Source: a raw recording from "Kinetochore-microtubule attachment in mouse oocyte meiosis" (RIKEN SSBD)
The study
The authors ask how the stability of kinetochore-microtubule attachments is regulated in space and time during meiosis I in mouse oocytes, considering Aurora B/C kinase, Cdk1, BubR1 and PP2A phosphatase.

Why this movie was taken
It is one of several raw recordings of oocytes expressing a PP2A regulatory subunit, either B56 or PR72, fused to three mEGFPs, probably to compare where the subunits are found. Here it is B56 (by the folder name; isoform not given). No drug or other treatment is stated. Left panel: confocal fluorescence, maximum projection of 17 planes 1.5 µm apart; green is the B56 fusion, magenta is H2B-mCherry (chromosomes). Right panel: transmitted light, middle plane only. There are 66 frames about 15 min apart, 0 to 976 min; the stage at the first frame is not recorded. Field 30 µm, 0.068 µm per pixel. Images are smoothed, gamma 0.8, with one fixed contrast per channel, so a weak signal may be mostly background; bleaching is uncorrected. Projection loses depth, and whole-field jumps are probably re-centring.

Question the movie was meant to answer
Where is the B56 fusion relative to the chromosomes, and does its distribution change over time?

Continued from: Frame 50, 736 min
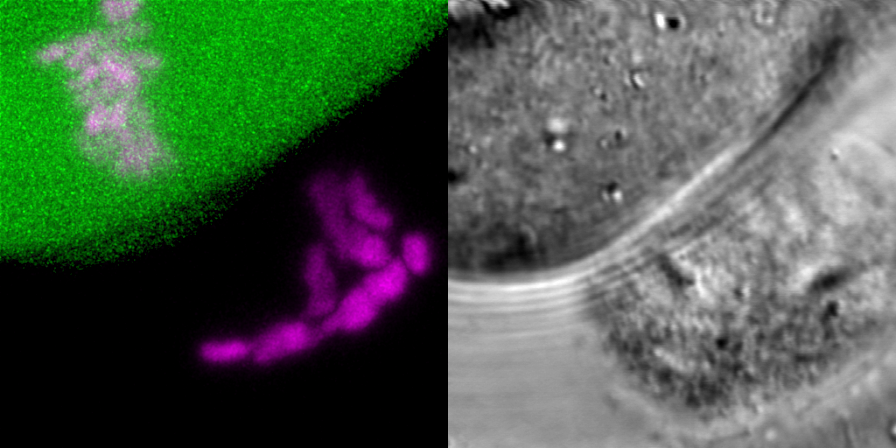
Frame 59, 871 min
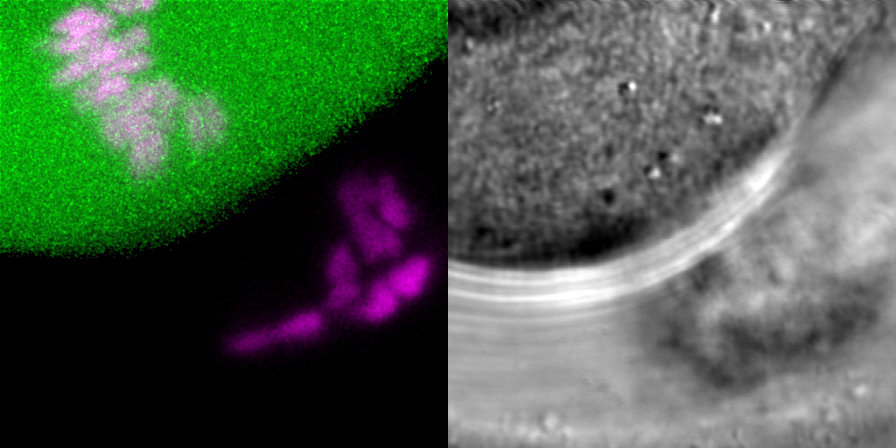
The egg is probably in metaphase II, but its band of sister-chromatid pairs still fluctuates. By 826–871 minutes several pairs lie parallel, as short bodies 3–4 µm long set across the band, and that shared orientation suggests kinetochore fibres holding sisters toward opposite poles. The band widens from about 9 to 11 µm at 856 minutes and returns to about 9 by 871. No sets separate, which fits the arrest that, in other work, Emi2 maintains by restraining APC/C until fertilisation. Alignment is still incomplete: a hazy group sits a few micrometres off the band at 871 minutes, probably deeper or beyond the well-imaged planes, and part of the set was outside the field earlier.

The ruptured polar body behaves as a dead cell. One chromosome cluster shifts slightly by 751 minutes, and then the whole arrangement stays fixed, without active forces evident. Dimming of individual rods at 811 minutes reverses by 826, so it is focus, not chromatin loss. B56 does not return there.

In the egg, B56 remains diffuse, without kinetochore foci even on the aligned pairs.

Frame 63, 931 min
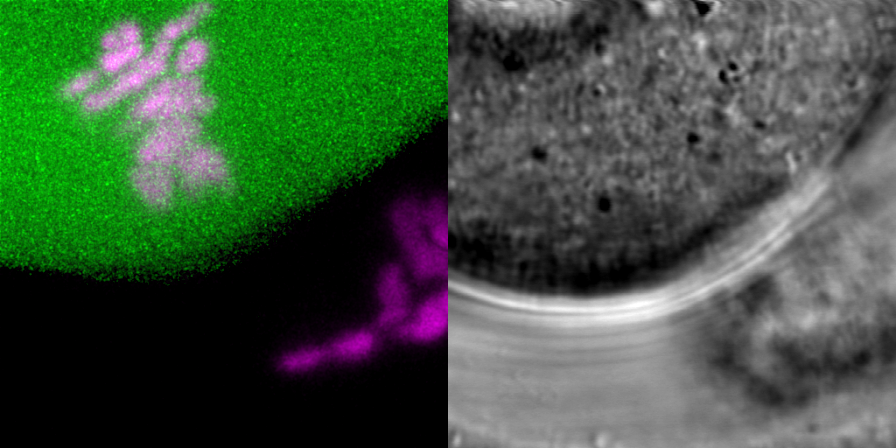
The egg remains in metaphase II, but it does not hold its sister-chromatid pairs in a steady plate. The off-band group seen at 871 minutes merges with the band by 886, and by 916 minutes the pairs form a fairly coherent column about 13 µm long, with many lying parallel across it. The band widens from about 9 µm at 901 minutes to 11–12 µm at 931, as it loosens again: several rods are tilted more steeply, rounded bodies stand at its side, and one straight element about 6 µm long may be two pairs end to end. Kinetochore attachments may still be shifting, or spindle rotation may be exposing overlapped pairs. No two sets separate, so anaphase II has not begun.

B56 stays diffuse in the egg, without chromosomal foci; its brightening around 901 minutes reverses. The dead polar body keeps the same chromosome arrangement as it drifts partly out of field, and no B56 returns.

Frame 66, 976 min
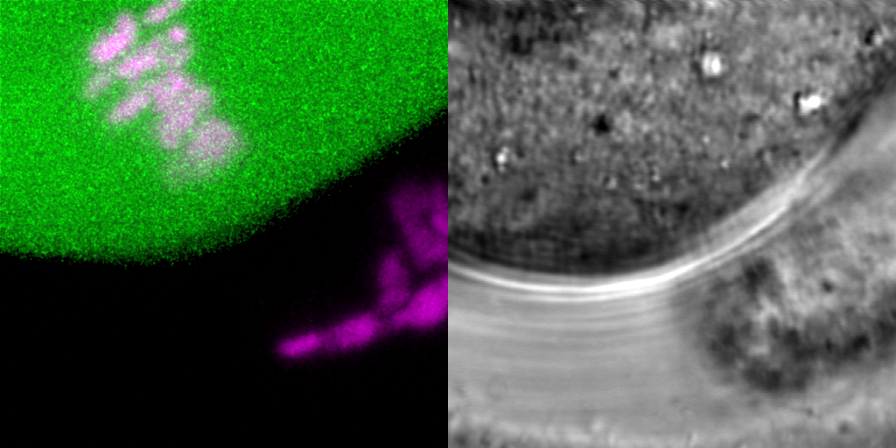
The egg stays in metaphase II and draws its sister-chromatid pairs back into a more ordered band. The pairs crowd together by 946 minutes, and by 961–976 several stand parallel as separate rods 3–4 µm long. The band narrows from 11–12 µm at 931 minutes to about 10 µm, although the field edge cuts off part of it. The rods now lie roughly parallel to the nearby egg surface, fitting a spindle along the cortex. The loosening at 931 minutes was therefore reversible, probably through attachment adjustment or spindle rotation. The two sister sets do not separate, so the movie ends without anaphase II, consistent with arrest.

B56 remains diffuse and forms no chromosomal foci. Across the movie it is excluded from the nucleus, spreads after breakdown, becomes broadly brighter in the meiosis I spindle zone, and forms a compact structure only at the probable midbody; weak kinetochore binding could still be hidden by the cytoplasmic pool.

The dead polar body keeps its chromosome arrangement. Its chain's tip fades at 946 minutes and returns, so that is focus, not chromatin loss.

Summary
A prophase I oocyte keeps most of the large B56 fusion out of its nucleus (0 min). Nuclear envelope breakdown by 15 min, probably driven by Cdk1, lets B56 mix throughout while chromatin condenses. Bivalents disperse by 165 min, probably pushed by unlabelled microtubules, and diffuse B56 becomes brighter in the granule-poor zone around them. From 225 min, several bivalents stretch as if homologues were pulled toward opposite poles. Their band is tightest at 315 min but reopens by 330 and never holds as a plate, with one bivalent clearly unaligned at 390. Homologues separate by 405 min, and the tracked set clusters by 435–450. It reopens by 480 without an evident nucleus, passing directly toward meiosis II. By 480–496 min, a polar body and a B56-rich probable midbody are visible. The egg's chromosomes scatter until about 541 min, then form a band that loosens and tightens through 976 min without sister separation, consistent with metaphase II arrest. The polar body loses its diffuse B56 between 721 and 736 min, probably by rupturing, while its H2B-marked chromosomes remain.

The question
The movie answers partly. B56 is largely nuclear-excluded at 0 min and even at 30 min. It then becomes broadly brighter in the meiosis I spindle zone, by roughly 15% at 90 min and 25–40% at 180–390 min, and concentrates at the probable midbody at 480–526 min, with a remnant seen on and off to 661. In two PR72 oocytes of the same dataset that zone is mostly dimmer than its surroundings, so organelle exclusion alone does not easily explain the B56 pattern. No kinetochore or centromere foci appear here, including on stretched bivalents (225–390 min) or aligned sister pairs (961–976 min). A sibling B56 oocyte (L21) does show foci at bivalent ends and on meiosis II chromosomes, against a much weaker diffuse signal. Its isoform or expression level may differ; in human cells, B56 isoforms divide between centromere and kinetochore [PMC6398977]. The cytoplasmic pool could therefore hide binding here, so absence is not shown. Fluctuating brightness prevents judging total amount, and without kinetochore markers or perturbation, function remains untested.

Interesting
1. The oocyte enters anaphase I by 405 min although one bivalent was still off the band at 390. The checkpoint may tolerate it, or it may have aligned between frames; I am moderately sure of the misalignment, unsure of the cause. Imaging each minute with kinetochore and Mad2 markers, then counting egg chromosomes, would test this.

2. B56 concentrates at the probable midbody, and two sibling B56 oocytes (L13, L21) form a similar bright body as they divide. PP2A-B56 could oppose Aurora B/C or regulate abscission there. I am confident of the enrichment, less so of identity or function. Staining tubulin, MKLP1 and endogenous B56, with a binding-deficient B56 and a 3×mEGFP control, would help.

3. The polar body holds much less diffuse B56 than the egg from 541 min, long before rupture. This could reflect early leakage, local degradation or imaging depth; I am unsure which. Full-depth imaging with an inert cytoplasmic dye and a membrane-impermeant dye would distinguish these, and reduced light would test whether imaging promotes rupture.

